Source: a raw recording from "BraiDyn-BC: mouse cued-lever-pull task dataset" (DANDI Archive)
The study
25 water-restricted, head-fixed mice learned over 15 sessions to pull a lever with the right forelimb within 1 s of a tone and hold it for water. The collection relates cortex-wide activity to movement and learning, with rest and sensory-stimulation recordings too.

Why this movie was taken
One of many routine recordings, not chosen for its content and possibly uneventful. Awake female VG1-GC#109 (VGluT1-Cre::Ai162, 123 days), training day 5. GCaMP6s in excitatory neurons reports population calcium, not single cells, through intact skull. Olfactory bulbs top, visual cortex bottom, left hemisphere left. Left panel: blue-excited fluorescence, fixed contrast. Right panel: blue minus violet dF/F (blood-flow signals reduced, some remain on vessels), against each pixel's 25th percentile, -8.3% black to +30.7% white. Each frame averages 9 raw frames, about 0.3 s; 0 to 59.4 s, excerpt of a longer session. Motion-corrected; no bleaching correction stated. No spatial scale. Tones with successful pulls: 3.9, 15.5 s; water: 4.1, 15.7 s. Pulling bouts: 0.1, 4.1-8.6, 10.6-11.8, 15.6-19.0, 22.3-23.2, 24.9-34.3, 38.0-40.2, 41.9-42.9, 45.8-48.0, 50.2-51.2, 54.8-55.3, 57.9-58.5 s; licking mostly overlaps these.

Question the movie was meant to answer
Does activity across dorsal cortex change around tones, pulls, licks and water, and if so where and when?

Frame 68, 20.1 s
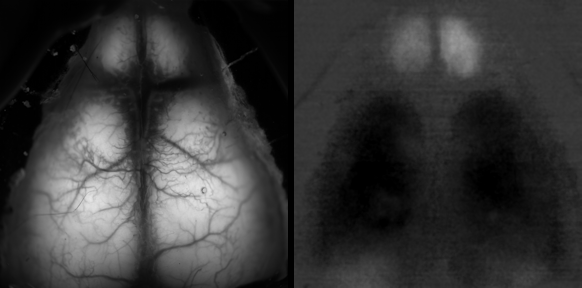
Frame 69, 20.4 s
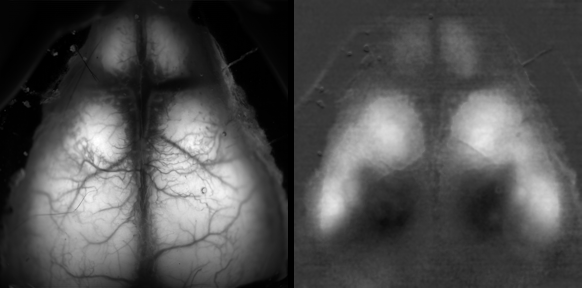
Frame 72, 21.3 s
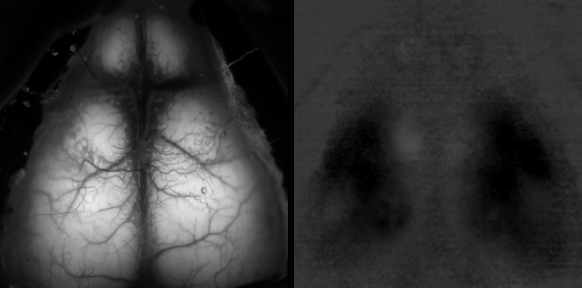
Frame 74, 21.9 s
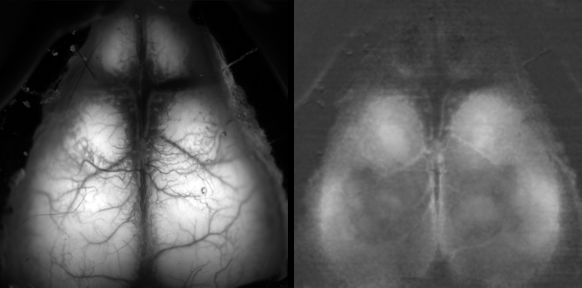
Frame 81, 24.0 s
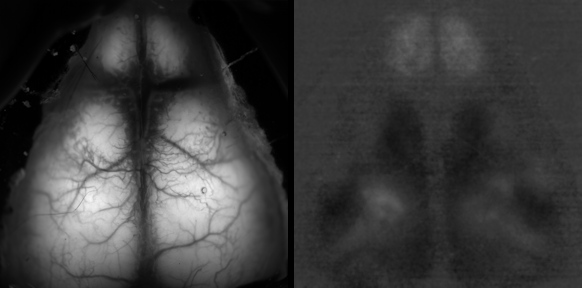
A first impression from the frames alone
Frontal-lateral cortex flips from deep suppression to a near-maximal bilateral burst in about 0.3 s in a nearly still mouse. Seen: at 20.1 s this cortex is below baseline; at 20.4 s it is among the brightest in the excerpt, with a sharp posterior border, while central-posterior cortex stays dark. It has collapsed by 21.0 s. Similar bursts occur at 44.7 and 57.6 s. No tone, water or pull is logged at 20.4 s, and the notes report that the load sensor is almost silent. Known: quiet-state population events can be bilaterally synchronous, and some GCaMP6 lines show epileptiform events strongest in anterolateral cortex, though not reported in VGluT1(Slc17a7)-Cre;Ai95 mice (PMC5604087). Inference: synchronous release from an off-period, unlogged whisking, or a line-specific hypersynchronous event. The burst from a deep trough is the least explained event here.

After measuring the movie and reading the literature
Brief two-sided frontal cortex flash in quiet mice
While a mouse sat almost still, the front and side of its cortex lit up on both sides for about half a second and went dark again; similar brief flashes occur in 2 of the 4 mice looked at, and these data cannot say whether they are normal quiet-state bursts, small face movements or a seizure-like side effect of the mouse line.

First, what could not be tested: no face video, no unaveraged frames and no electrical recording were available, so the cause of this burst is open. Three explanations remain live.

The event itself is real. Between two 0.3 s frames frontal cortex on both sides rose from about -6% to +23%, with a lateral strip, while posterior cortex stayed dark; within 0.6 s it was over. Blue alone carries the step, implied violet barely changes, nothing moves and posterior cortex excludes a lamp flash. Averaging nine frames cannot create such a rise, but it hides its true speed and width. The 25th-percentile baseline decides what looks 'suppressed', and one-minute excerpts cannot give rates.

Counts: 3 of 198 steps in this clip exceed 15 points, all with this map. One of them, 57.6 s, comes just before licking, so 20.4 and 44.7 s are the unexplained ones. Brief large frontal peaks occur in 2 of 6 movies and 2 of 4 mice: 2 of 8 large peaks here and 6 of 8 in a different, resting mouse, 5 of those 6 with the frontal-lateral map. The sixth is posterior-weighted. None occurs in this mouse on day 4 or under anaesthesia, nor in two males.

The lows before bursts are ordinary in this clip: each follows the end of a bout. Bursts follow 5 of 8 lows here, but 2 of 8 at rest and 0 of 2 on day 4, so release from an off-period is not a general account.

I favour a quiet-state synchronous burst (about 45%). Large frontal steps favour low-load bins in 6 of 7, 7 of 8 and 3 of 3 cases, though only the first passes a circular-shift test (p 0.035, 0.076, 0.157). The map is a common one: small steps match it in day 4 and under anaesthesia. Against this reading, most quiet movies lack the brief form. A small unlogged face movement (about 25%) fits the map's appearance before logged movements. A line-specific epileptiform-like event (about 25%) fits the brief, prominent peaks of PMC5604087, but the dataset paper denies such activity, the bursts vary in map, and a male shows similarly abrupt posterior steps.

Bilateral spontaneous events, pre-movement frontal activity and anterolateral epileptiform events are all known. What is left is a small, concrete prompt: rerun the prominence-width test on 30 Hz resting data, mouse by mouse, beside the face video.

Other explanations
1. Unlogged whisk, twitch or other face movement, about 25%. For: frames shortly before logged licks or pulls (3.6, 21.6, 57.6 s) have similar maps, 0.79-0.94. Against: load about 0.1 at 20.4 and 44.7 s. Face video not available here. Anaesthetised whisker trials were too global to locate barrel cortex, so 'whisker cortex' is also unverified.
2. Line-specific epileptiform-like event, about 25%. For: brief (half-prominence width 0.47 s), 27.8 points prominent, bilateral, anterolateral; in the resting mouse brief large peaks stand apart in the prominence-width plot, the kind of plot used in PMC5604087. Against: only 2 such peaks in this clip; one of the 6 at rest is posterior; a male (rec_16130999) also has large abrupt steps in posterior, probable visual, cortex (2.4 and 58.5 s, 21 and 18 points), so abrupt size alone is not specific; PMC12307678 says its animals lacked aberrant short, large events (Fig. S2 not available); PMC5604087 found 0 of 7 in Slc17a7-Cre;Ai95, though 1 of 5 in Slc17a7-Cre;Camk2a-tTA;Ai93. No LFP.
3. Haemodynamic, motion or lamp artefact, under 2%.
4. Remainder, about 3%: other or mixed causes. Off-period rebound is a sub-case of the leading reading, under 15%.

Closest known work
Nearest: PMC5604087 (opened), epileptiform events in GCaMP6 lines. Same: large (>10% dF/F), brief, bilateral, strongest in antero-lateral cortex, no obvious behaviour. Differs: mainly Emx1-Cre;Ai93; Ai162 not in its table; events there are backed by LFP. What is left as new: only that brief large bursts of this form occur in 2 VGluT1-Cre::Ai162 mice, with cause unknown.
PMC9671502 (opened): widefield motor-cortex activity changes seconds before self-initiated pulls and limb movements. Differs: multi-second signals before known movements.
PMC5401891 (opened): slow-wave motifs towards awakening; cites active/silent alternation in resting wakefulness. Differs: voltage, mostly sedated.
PMC6510533 (abstract only): ongoing fluctuations largely bilateral in behaving mice.
PMC13326863 (abstract only): spontaneous whisking with subtle body twitches; auditory cortex.
PMC6086366, PMC6632233 and PMC3928052 could not be opened, so the literature check is incomplete; the first (I believe the TIGRE2.0 reporter paper, recalled) and the second (bilateral slow waves in awake mice) are the likeliest to cover this.

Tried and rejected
Violet-driven step, motion, lamp flash, duplicate frames: rejected. Trough as a general trigger: not supported outside this clip. Locating barrel cortex from anaesthetised whisker trials: failed. Locking to the next lick or pull: not significant. Mirror correlation of 1.0 compared an image with itself and was discarded; valid value 0.98. Map match between mice uses the best of many shifts; across all steps the median such correlation is 0.11-0.33 and the 95th percentile 0.61-0.81, so 0.82-0.83 matches are weak and only 0.92-0.94 (3 events) are strong; small steps in day 4 (8) and the anaesthetised movie (4) also exceed 0.82, so the map itself is a common spontaneous pattern. Frontal ROIs in other mice were placed by eye; only ROI shift, not atlas registration, was tested.

